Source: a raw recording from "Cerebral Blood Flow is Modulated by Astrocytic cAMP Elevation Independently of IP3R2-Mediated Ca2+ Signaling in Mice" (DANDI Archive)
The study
The authors ask whether a rise in cAMP in astrocytes, the cells that wrap brain blood vessels, changes vessel diameter, and whether calcium release through the IP3 receptor type 2 (IP3R2) is needed. AAV expresses bPAC, a bacterial enzyme that makes cAMP under blue light, in mouse cortical astrocytes.

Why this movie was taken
It is one of many recordings, in knockout and wild-type mice, with blue-light pulses or startle as stimuli; it was not chosen for what it shows and may be uneventful. An awake female IP3R2 knockout, 14 weeks, is filmed over somatosensory cortex with a one-photon macroscope. Left: fluorescence of a red astrocytic calcium indicator, brighter when calcium rises; vessels are dark and single cells are not resolved. Right: smoothed change from the first 14 s (mid-grey none, white brighter, black dimmer; ±20%). Blood volume, movement and bleaching also alter brightness; neither motion nor bleaching is corrected. Blue light is on from 14.2 to 15.2 s; the even flash then is light leaking into the camera. Excerpt of 0 to 89.4 s, 150 frames 0.6 s apart, each averaging 3 raw frames. Scale not recorded; view may be rotated or mirrored.

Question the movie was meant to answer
Without IP3R2, does the astrocyte calcium signal or the appearance of the vessels change after the light pulse, and if so when, where and in which direction?

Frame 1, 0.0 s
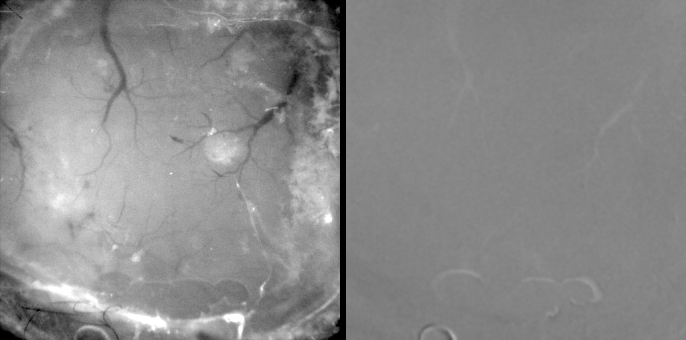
The astrocytes of this awake mouse's cortex are at rest, before any blue light. They tile the tissue beneath the branching surface vessels, and their endfeet wrap vessels that dive inward. Their calcium indicator makes the tissue glow, while blood carries no indicator and haemoglobin absorbs light, so the vessels stand out as dark trees. From this view alone I can't sort arteries from veins.

In other work, Gq-coupled receptors such as those for noradrenaline release astrocyte calcium from the endoplasmic reticulum, largely through IP3R2, which this animal lacks; knockout astrocytes keep only small, sporadic calcium events (PMC12293227). Vessel calibre is set mainly by mural cells, which relax or contract in response to signals from neurons, endothelium and perhaps astrocytes. The light pulse will make bPAC produce cAMP inside astrocytes, testing whether that second messenger can alter calcium or vessels without this release route.

For now the parenchyma sits about 1% above its 14 s average, evenly, with no calcium wave or active patch. The main vessel trunks are brighter still, by about another half percent, so they probably hold a little less blood, or are slightly narrower, than during the rest of the baseline; a small brain shift could contribute. Such spontaneous drift in tone is common in awake mice, and later vessel changes must exceed it.

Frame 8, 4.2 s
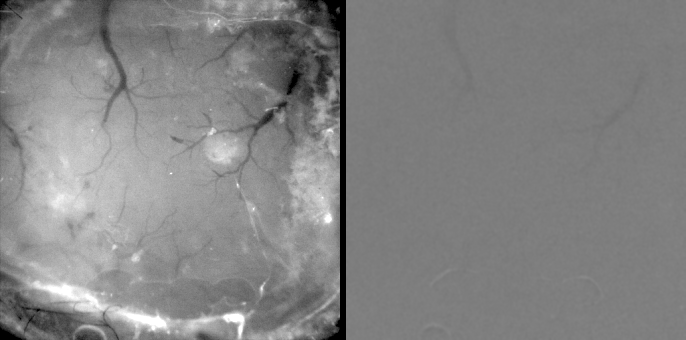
The surface vessels are filling with blood on their own, ten seconds before the light pulse. Both large trees go from slightly brighter than their baseline at 0 s, through no difference near 1.2 s, to slightly darker by 2.4 s, and they remain so through 4.2 s. Haemoglobin absorbs more light when a vessel widens or holds more blood, so mild dilation is the likeliest reading. Each trunk darkens along its length, without the paired bright and dark edges that a sideways shift would leave, although a small focus change remains possible.

Because two separate trees change together, the drive is probably shared, such as slow vasomotion, a fluctuation in arousal or blood pressure. bPAC has not been activated, so light-driven cAMP cannot be the cause.

The astrocytes show no calcium wave or local patch. The parenchyma dims very slightly and evenly, which extra capillary blood or bleaching could explain without any fall in calcium.

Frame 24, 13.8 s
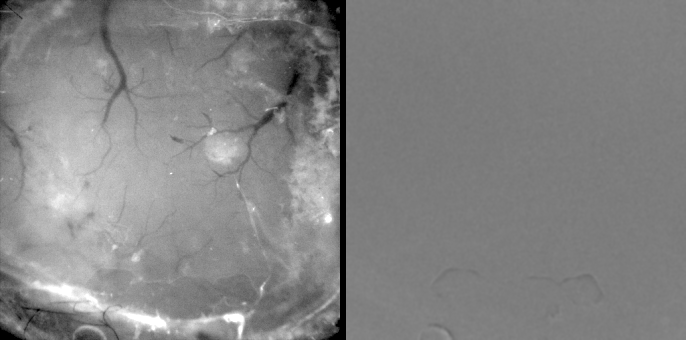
The surface vessels relax from their slight dilation and end the baseline near their average calibre, just before the light pulse. The darkening along both trunks has gone by 6.0 s. They then turn faintly brighter near 8.4 to 9.0 s, probably holding slightly less blood, darker again around 10.8 to 11.4 s and brighter once more at 12.6 s, before fading into the background by 13.8 s. These swings are only about half a percent or less, but the two trees change together, which supports a shared drive such as vasomotion or arousal, in which mural cells gently contract and relax. They also show how much the vessels vary without bPAC activation.

The astrocytes still show no calcium wave or active patch. The whole cortex dims evenly by about 1% at 7.8 s and 1.4% at 11.4 s, and each time recovers to its average within about two seconds. Bleaching can't reverse like this. The deeper dip comes as the trunks darken, so a brief rise in tissue blood is the likeliest reason, although the first dip comes without such filling and a change in the light reaching the whole field is possible. Later even, whole-cortex changes of this size need no calcium explanation.

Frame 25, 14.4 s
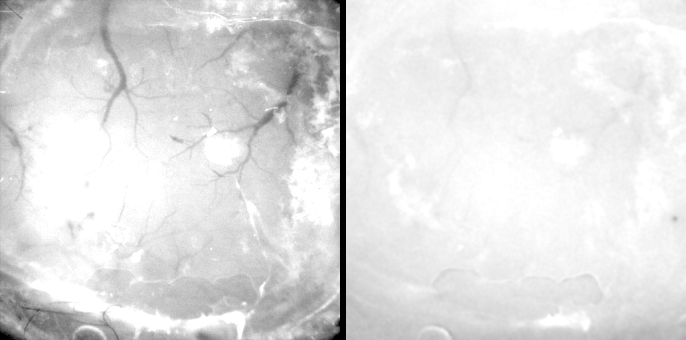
The blue light is now reaching the cortex, so bPAC in the transduced astrocytes should be starting to turn ATP into cAMP. In neurons, cAMP-gated currents peaked about 1.2 s after a flash on bPAC and took about 10 s to fall by half (PMC8522238), but nothing here reports cAMP directly.

The astrocytes' calcium can't be read at this moment. Between 13.8 and 14.4 s, tissue and vessels jump by nearly 20% and the bright borders of the window by a little less, all in a single step, which is leaked blue light and not a calcium wave spreading between cells. The added light is strongest in patches that were already bright, probably because of uneven illumination and extra tissue fluorescence.

The main vessel trunk gains slightly less brightness than its surroundings. Haemoglobin absorbs blue light strongly, so this is probably optical and not dilation; the trunks keep their calibre. Any real response must be judged after 15.2 s.

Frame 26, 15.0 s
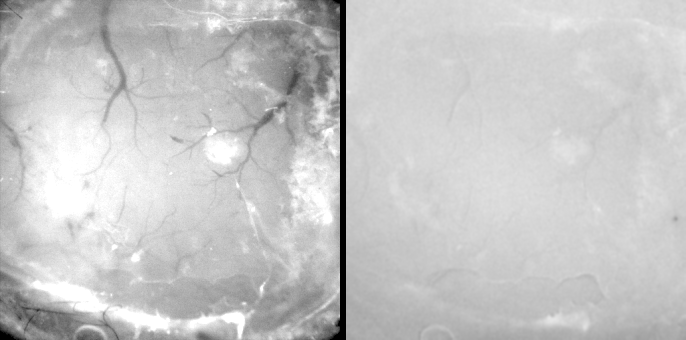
The astrocytes are at the end of their blue-light exposure, so any bPAC-made cAMP should now be building up inside them, although nothing here reports it. In other work, bPAC takes seconds to tens of seconds to switch itself off and phosphodiesterases then clear the cAMP, so a response could still begin after the light ends.

The astrocytes' calcium remains unreadable. The whole field is less bright than at 14.4 s but still well above baseline, and tissue, window borders and bright patches fall together. A frame averaging lit and unlit moments would do this, so the drop is the leaked light fading and not calcium falling.

Both vessel trees and some fine branches stand out slightly darker than the tissue in the change map, but their calibre in the fluorescence view looks unchanged. Blood's absorption of the remaining light probably accounts for most of this; slight dilation can't be excluded, though it would be early for a cAMP-driven response.

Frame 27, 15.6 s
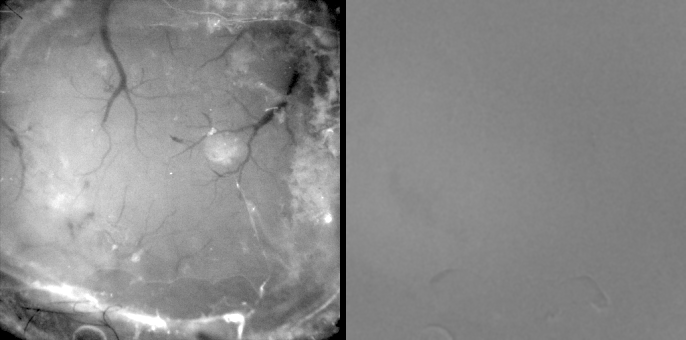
The astrocytes show no immediate calcium surge after the blue light, and their calcium can be read again now that the leaked light has gone. The tissue drops back to almost its baseline level in one 0.6 s step, confirming that the flash was optical. A faint, smooth excess remains over the brighter side of the cortex, without a wavefront or active patch. It could be an early calcium rise, but residual light or a brief blue-light effect on the red indicator, known for some of these proteins, would look similar. It needs to persist or grow to count as a response.

The vessels are close to their resting calibre: both trees, dark against the tissue at 15.0 s, have vanished from the change map. This supports blood's absorption of blue light over dilation as the cause. Any cAMP that bPAC made is probably still present, but mural cells show no response yet. Thin paired edges near the window border suggest slight movement.

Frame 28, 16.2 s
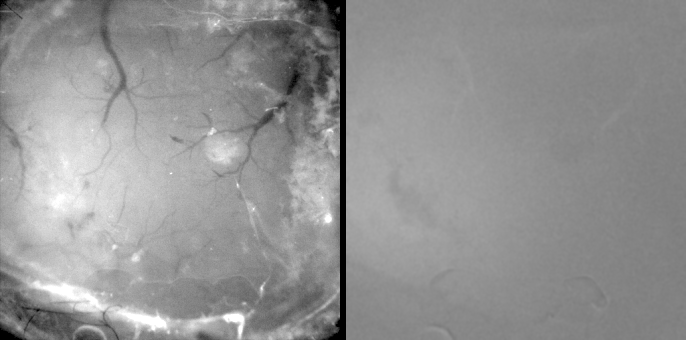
The astrocytes are probably raising their calcium across much of the cortex, about a second after the blue light ended. The faint excess seen at 15.6 s has grown to a few percent, so residual light or a fading effect on the indicator now explains it poorly. The rise is broad and smooth, stronger on the side that led before, with no travelling front. Lower blood volume could add to it. If it is calcium, it doesn't need IP3R2; cAMP-driven entry or another release route are guesses, as is arousal triggered by the light.

One curved patch over especially bright tissue lags behind its surroundings. The flash brightened such patches most, so leaked light again fits poorly; the cells there may respond less, or steady background fluorescence may dilute their change.

Parts of both trunks look faintly brighter than nearby tissue, hinting at slight constriction, but this is within their baseline swings.

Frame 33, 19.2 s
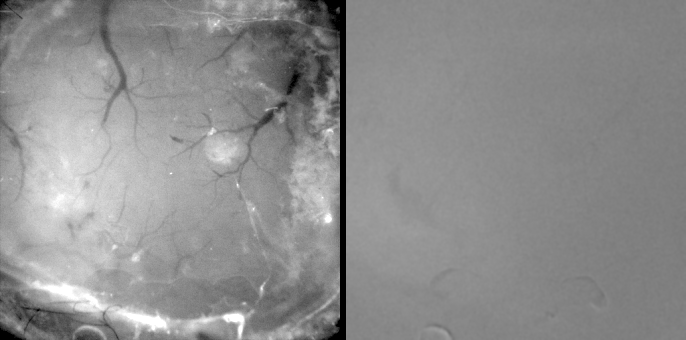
The astrocytes' calcium rise, if it is one, is brief, but it fades in steps. The cortex brightens a little further to a peak near 16.8 s, about 1.6 s after the light ended, reaching about 7% on the side that led and under 2% on the far side. It then drops in place by 18.0 s and almost levels off, so that at 19.2 s the leading side still keeps about half its peak while the far side is back at baseline. The curved patch stands out less because its surroundings fall back towards it. A peak this early suggests a transient response more than a sustained effect of lingering cAMP; lower then higher tissue blood volume could contribute.

The vessels make a short swing of their own. The trunks lose their faint brightness, turn darker by 17.4 s, are darkest at 18.0 s with some branches included, and nearly fade into the tissue by 19.2 s. Mild dilation and recovery is likely. It is only slightly larger than the baseline swings, and with two trees moving together, arousal or vasomotion explains it as well as cAMP; blue light alone can also relax arteriolar muscle in mice without opsins (PMC5290324). The tissue hardly changes as the trunks recover, so surface-vessel blood doesn't account for the remaining excess.

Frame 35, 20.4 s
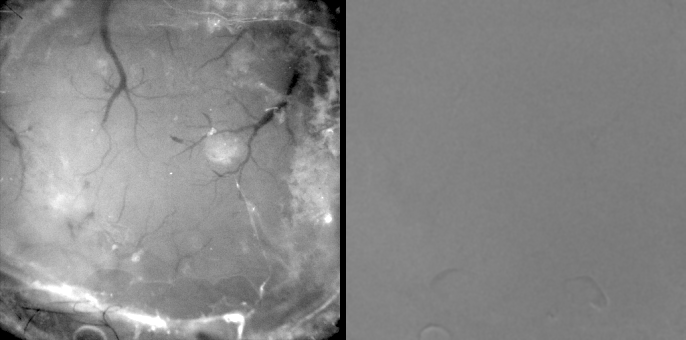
The astrocytes' probable calcium rise is close to its end, about five seconds after the blue light went off. The excess on the leading side fades through 19.8 s, and by 20.4 s the cortex as a whole averages close to its baseline level. It isn't quite even: the leading side is still about 1% above baseline while the far side is a little below it, so a small regional excess survives. The decline is smooth and happens in place, with no retreating front. If this was calcium, the cells are probably pumping it back into stores or out across their membranes, without needing IP3R2 to start or stop the event. bPAC-made cAMP may well outlast it, which would suggest that cAMP alone doesn't hold calcium up.

The curved patch almost disappears as its surroundings fall towards its level, so that tissue simply took less part in the rise and was not actively dimming.

The vessel trees remain blended into the tissue, near their resting calibre, with no sustained dilation or constriction so far. Faint edges near the window border persist, consistent with a small residual shift.

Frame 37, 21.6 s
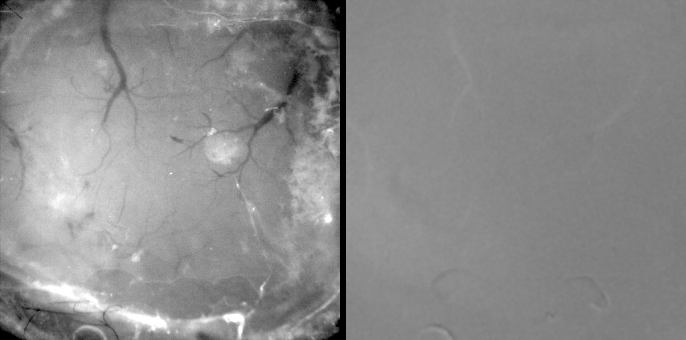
The surface vessels are probably beginning to constrict or hold less blood, about six seconds after the blue light ended. The vessel at the cortex's edge and the first trunk turn faintly brighter than the tissue at 21.0 s, and by 21.6 s both trees are clear. Each brightens along its length without paired edges, so reduced blood absorption fits better than a shift. Mural cells contracting under a shared drive, such as noradrenaline released with arousal, or vasomotion could do this; a delayed effect of astrocyte cAMP is also possible. The change is still no larger than the baseline swings.

The cortex brightens again, to nearly 3% above baseline on the side that led before but hardly at all on the far side, and the curved patch lags once more. Astrocyte calcium may be climbing again in the same territory. Tissue and vessels brighten together, so falling blood volume could explain part of it, but the vessels changed in both trees and the tissue mainly on one side. A fall in blood would have to be strongest there, so a regional astrocyte signal remains a reasonable reading.

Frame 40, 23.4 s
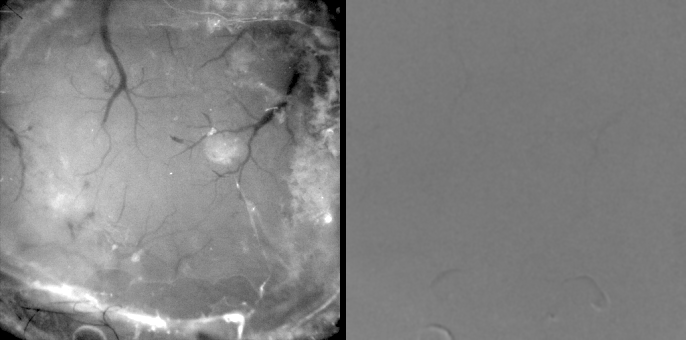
The surface vessels reverse their brief constriction and now probably hold slightly more blood than in the baseline. Both trees stay faintly bright at 22.2 s, blend into the tissue by 22.8 s and turn faintly darker by 23.4 s. They were also dark at 18.0 s and bright at 21.6 s, so this looks like an oscillation in mural-cell tone, probably from vasomotion or arousal, and not a sustained response to cAMP. The swings remain similar in size to those before the light.

The astrocytes' second possible calcium rise also ends, and with it the regional excess that followed the light. The cortex holds at 22.2 s, then dims to about 1% below baseline by 23.4 s, when the two sides match again and the curved patch merges with its surroundings. The leading side falls more than twice as far as the far side. More blood in the tissue probably explains the shared part of the dimming, because the trunks darken together with it. The extra fall on the leading side may be astrocyte calcium returning to rest, about eight seconds after the light ended. Bleaching is too slow for a drop this quick.

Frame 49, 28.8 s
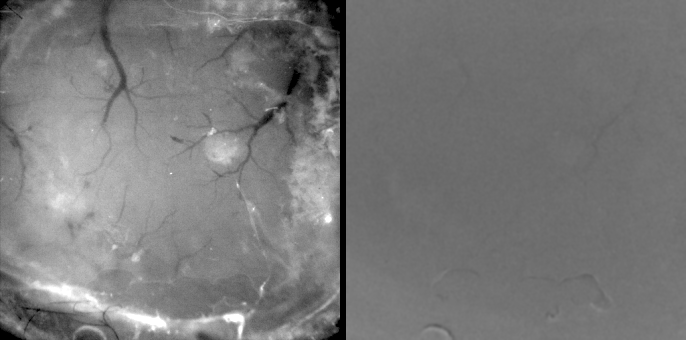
The surface vessels complete another small cycle of tone, so their changes after the light look increasingly like an oscillation. The trunks stay faintly dark at 24.0 s, turn brighter than the tissue by 25.2 s, are clearest at 26.4 s with the edge vessel included, fade through 27.0 s and are dark again by 28.8 s. Blood content therefore probably falls and then rises, with dark phases near 18, 24 and 29 s, roughly five seconds apart. Mural cells driven by vasomotion or fluctuating arousal fit this better than a lasting cAMP effect, though cAMP could modulate the rhythm.

The astrocytes show no wave or active patch. The cortex recovers to near baseline at 26.4 s, then dims broadly to a few percent below it as the trunks darken. More tissue blood plus bleaching could explain this, although lower calcium is possible. The especially bright patch beside the forked trunk dims slightly less, again consistent with steady background fluorescence diluting its change.

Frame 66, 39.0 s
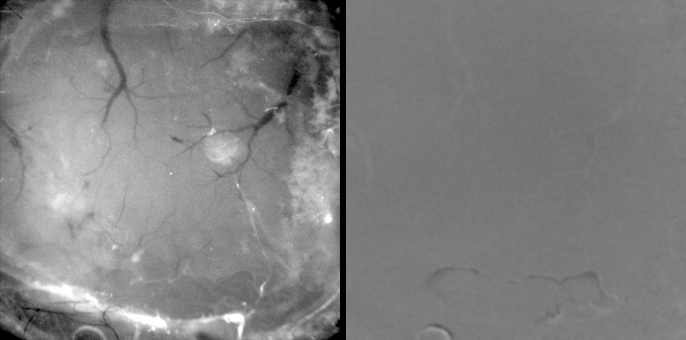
The surface vessels keep fluctuating around their resting tone up to 24 s after the blue light, with no lasting dilation or constriction. The darkening along the trunks is gone by 30.6 s. The first trunk and the edge vessel are at most faintly bright near 33 s, the forked trunk turns faintly dark at 37.2 s, and by 39.0 s the first trunk and edge vessel are clearly brighter than the tissue, probably holding less blood. The forked trunk brightens only in part, and the edges near the window border thicken at the same moment, so a small brain movement probably contributes. The swings here are weaker and less regular, so the five-second rhythm I suggested looks less secure.

The astrocytes show no wave or active patch. The cortex stays about 1 to 3% below baseline, dimming near 31.2 to 32.4 s and again near 37.2 s and partly recovering by 35.4 and 39.0 s. Its low points stay at the same level, about 3% down, so steady bleaching alone fits this offset poorly, and it can't produce the recoveries. Changing tissue blood explains the swings best; slightly lower astrocyte calcium could add to the offset.

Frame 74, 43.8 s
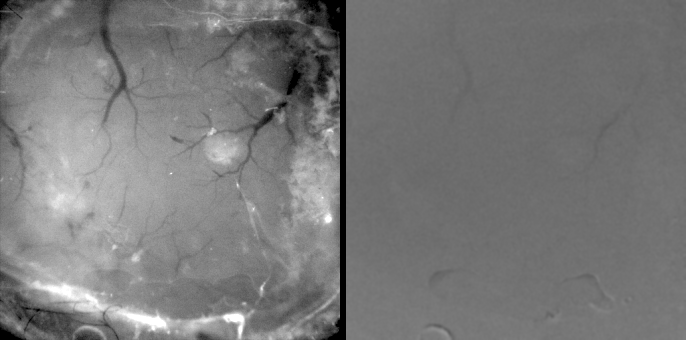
The surface vessels go through another full swing, the strongest so far, probably losing and then regaining blood 24 to 29 s after the blue light ended. The forked trunk joins the first by 39.6 s, and both trees are brightest at 40.8 s, fine branches included. The first trunk's brightening of about 1% is well above anything it showed before the light. They fade by 42.0 s, turn dark at 43.2 s and are darker at 43.8 s, especially along the forked trunk. The edges near the window border shrink while the trees brighten, so movement explains little of this peak. With dark phases at 37.2 and 43.8 s, the cycle is loosely six to seven seconds. Mural cells following vasomotion or arousal still fit best; a lasting cAMP effect should not reverse so quickly.

The astrocytes show no wave or active patch. The cortex recovers towards baseline, most on the side that led after the light, and peaks at 42.0 s, about a second after the trunks, before dimming by some 2% as they darken. The same unevenness without a light pulse means blood or optics can produce part of that pattern, though here it is only about a quarter as strong. Shared blood volume explains the swing most simply; a small calcium change can't be excluded.

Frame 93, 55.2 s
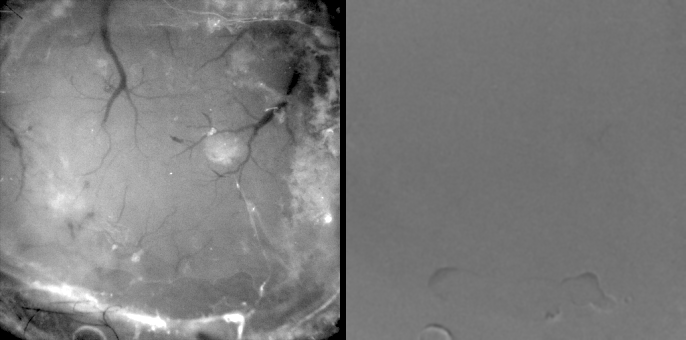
The surface vessels settle near their resting calibre and stay there to 55.2 s, 40 s after the blue light ended. The first trunk's darkening is gone by 45.6 s, and the forked trunk's has mostly gone, so both have probably lost the extra blood they held at 43.8 s. No comparable swing follows, so the six-to-seven-second cycle I suggested doesn't persist; irregular, arousal-linked changes in mural-cell tone now fit better than a steady rhythm.

The forked trunk keeps only a faint dark stretch, with a thin bright line beside or beyond it at several moments. With the edges near the window border also persisting, a small brain shift explains this better than local dilation.

The astrocytes show no wave or active patch. The cortex stays evenly 2 to 3.5% below baseline with slight flicker and ends the interval no lower than it was at 45.6 s. Bleaching probably contributes, but it should keep pulling the signal down, so slightly more tissue blood or a small, uniform fall in calcium may hold part of this lower level. If cAMP is still raised, it produces no visible new change in calcium or vessels here.

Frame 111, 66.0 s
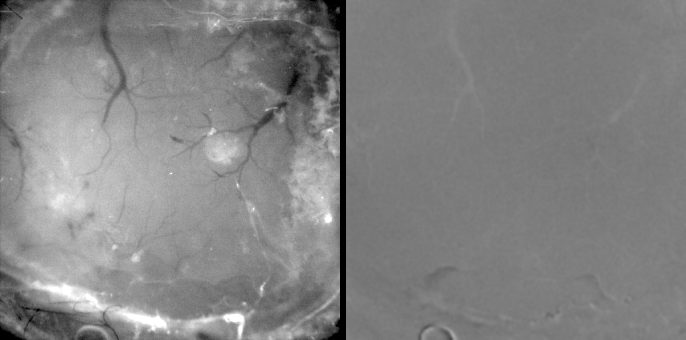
The surface vessels stay near resting calibre until about 60 s, then probably lose some blood in two steps, the second almost 50 s after the blue light ended. Both trees turn faintly brighter than the tissue at 61.2 s, blend in again by 62.4 s, then brighten at 64.2 s and are clear by 65.4 to 66.0 s, with the first trunk, its two daughter branches and the forked trunk brightening along their length. Mural cells contracting under a shared drive, such as arousal, fit best. A late cAMP effect can't be excluded, but a swing of the same size came and went near 40.8 s. New edges along the window border at 66.0 s suggest the brain also shifted, perhaps as the mouse moved, so part of the vessel change could be motion or focus.

The astrocytes show no wave or active patch. The cortex follows the vessels: it recovers to about 1.5% below baseline at 61.8 s, dips to about 3.4% below at 63.0 s, then brightens broadly to within 1% of baseline by 66.0 s. Bleaching can't produce these recoveries; less tissue blood explains them most simply, though a small, widespread calcium rise remains possible.

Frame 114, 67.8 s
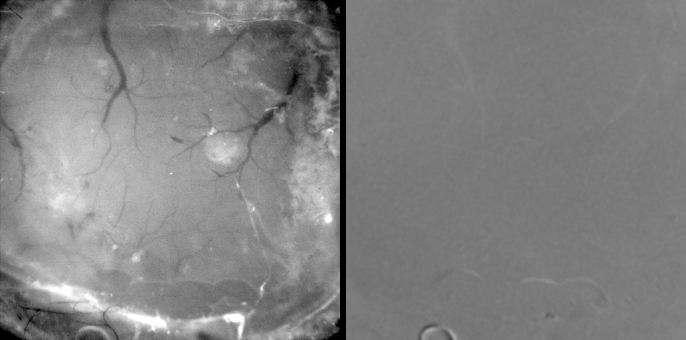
The surface vessels largely keep the reduced blood content they reached at 66.0 s. Both trunks remain brighter than the tissue at 66.6 and 67.2 s, and at 67.8 s they have lost only about a third of that contrast, so mural cells have relaxed slightly at most. This is too little change to call the constriction over, and it doesn't separate arousal from any late effect of cAMP.

The brain probably also moved. The scalloped boundary near the window border switches from mainly dark to bright edges between 66.0 and 66.6 s, then holds, as a small shift or focus change would produce; a calcium event would not be confined to this thin outline. Motion may therefore account for part of the trunks' slight fading.

The astrocytes show no wave or active patch. The cortex dips by about half a percent at 66.6 s and regains most of that by 67.2 s, so it ends this interval almost as bright as at 66.0 s. It stays close to baseline while the trunks stay bright, which fits less blood in the tissue and its vessels together; a small, widespread calcium rise would look much the same.

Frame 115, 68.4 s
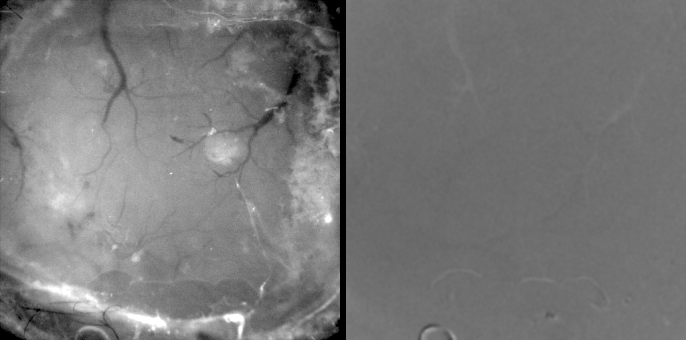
The finer vessels within the cortex probably fill with blood in a single step, while the surface trunks still hold less than in the baseline. Between 67.8 and 68.4 s the cortex dims by about 2%, and a blurred, branching network, probably vessels below the surface or small veins, appears as lines darker than the tissue between the two trees and below them. The first trunk, its fork and the other tree stay brighter than their surroundings and become slightly clearer, with little evidence of fresh constriction. Blood volume can therefore change differently in separate parts of the vascular bed, and mural-cell tone in the trunks doesn't follow the tissue here.

The astrocytes show no wave or active patch. More blood in small vessels is the simplest reason for the dimming, because the dark lines follow a vessel pattern, though a fall in astrocyte calcium could add to it. The window borders dim too, by about half to two-thirds as much, so part of the step may be scattered light, a focus change or a change in illumination. Bleaching is too slow for it. The boundary edges near the window border stay visible, so a small movement remains possible, and nothing here points to a late cAMP effect.

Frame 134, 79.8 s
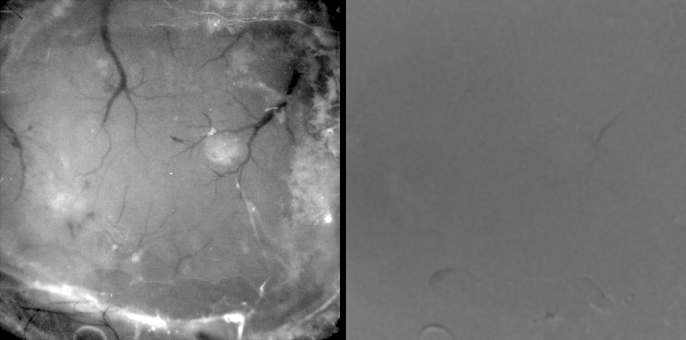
The surface vessels first lose a little more blood, then return to near resting tone and keep making swings, up to 65 s after the blue light, with no lasting dilation or constriction. Both trunks are brightest at 69.6 s, about 1% above the tissue along the first trunk, and still bright at 70.2 s. Within about a second they reverse: by 71.4 s both are faintly darker than the tissue, the forked trunk most, so they probably refill. The first trunk brightens again near 73.8 s and more clearly at 78.0 s, then fades by 79.8 s. The forked trunk follows loosely, ending with a short dark stretch that could be slight local filling or a small shift, since the edges near the window border change too. Irregular mural-cell tone still fits better than a late cAMP effect.

The astrocytes show no wave or active patch. From 70.8 s the cortex around and beyond the first trunk dims about 1% more than the opposite side and stays so. Extra tissue blood or lower calcium could do this; bleaching could add to it but would not begin so abruptly. Probably the same curved patch that lagged during the early rise now dims less than its surroundings; changing less in both directions favours dilution by steady background fluorescence over weaker-responding cells.

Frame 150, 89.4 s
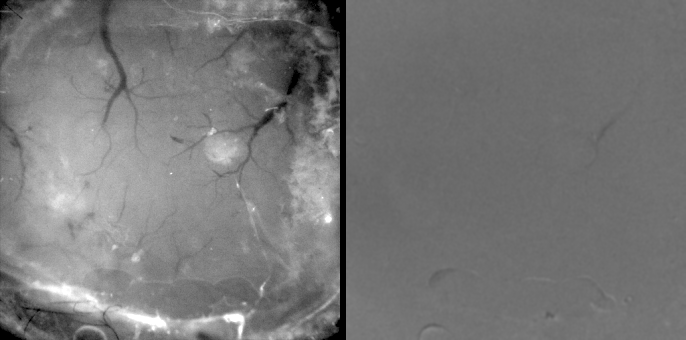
The surface vessels stay near resting tone to the end, 74 s after the blue light, with no lasting dilation or constriction. The first trunk mostly blends into the tissue, with slight brightening near 84.6 and 87.0 s. Only one stretch of the forked trunk changes clearly: its darkness weakens by 84.6 s, returns by 86.4 s and is clearest at 89.4 s. It may hold slightly more blood, but persistent edges near the window border leave a small shift possible, and a response to astrocyte cAMP should reach further than one segment unless bPAC expression is patchy.

The astrocytes show no wave or active patch. The cortex reaches its lowest level, about 4% below baseline, near 80.4 to 81.0 s, then fluctuates broadly between about 2 and 4% below it. Changing tissue blood over slow bleaching fits this.

Across this recording, the one candidate response without IP3R2 is the brief, broad brightening that peaks near 16.8 s, strongest on one side, whose regional excess lasts until about 23 s. It may be astrocyte calcium, but blood volume, light-evoked arousal or an effect of blue light on the indicator could contribute; one pulse, without a no-bPAC control, can't separate them.

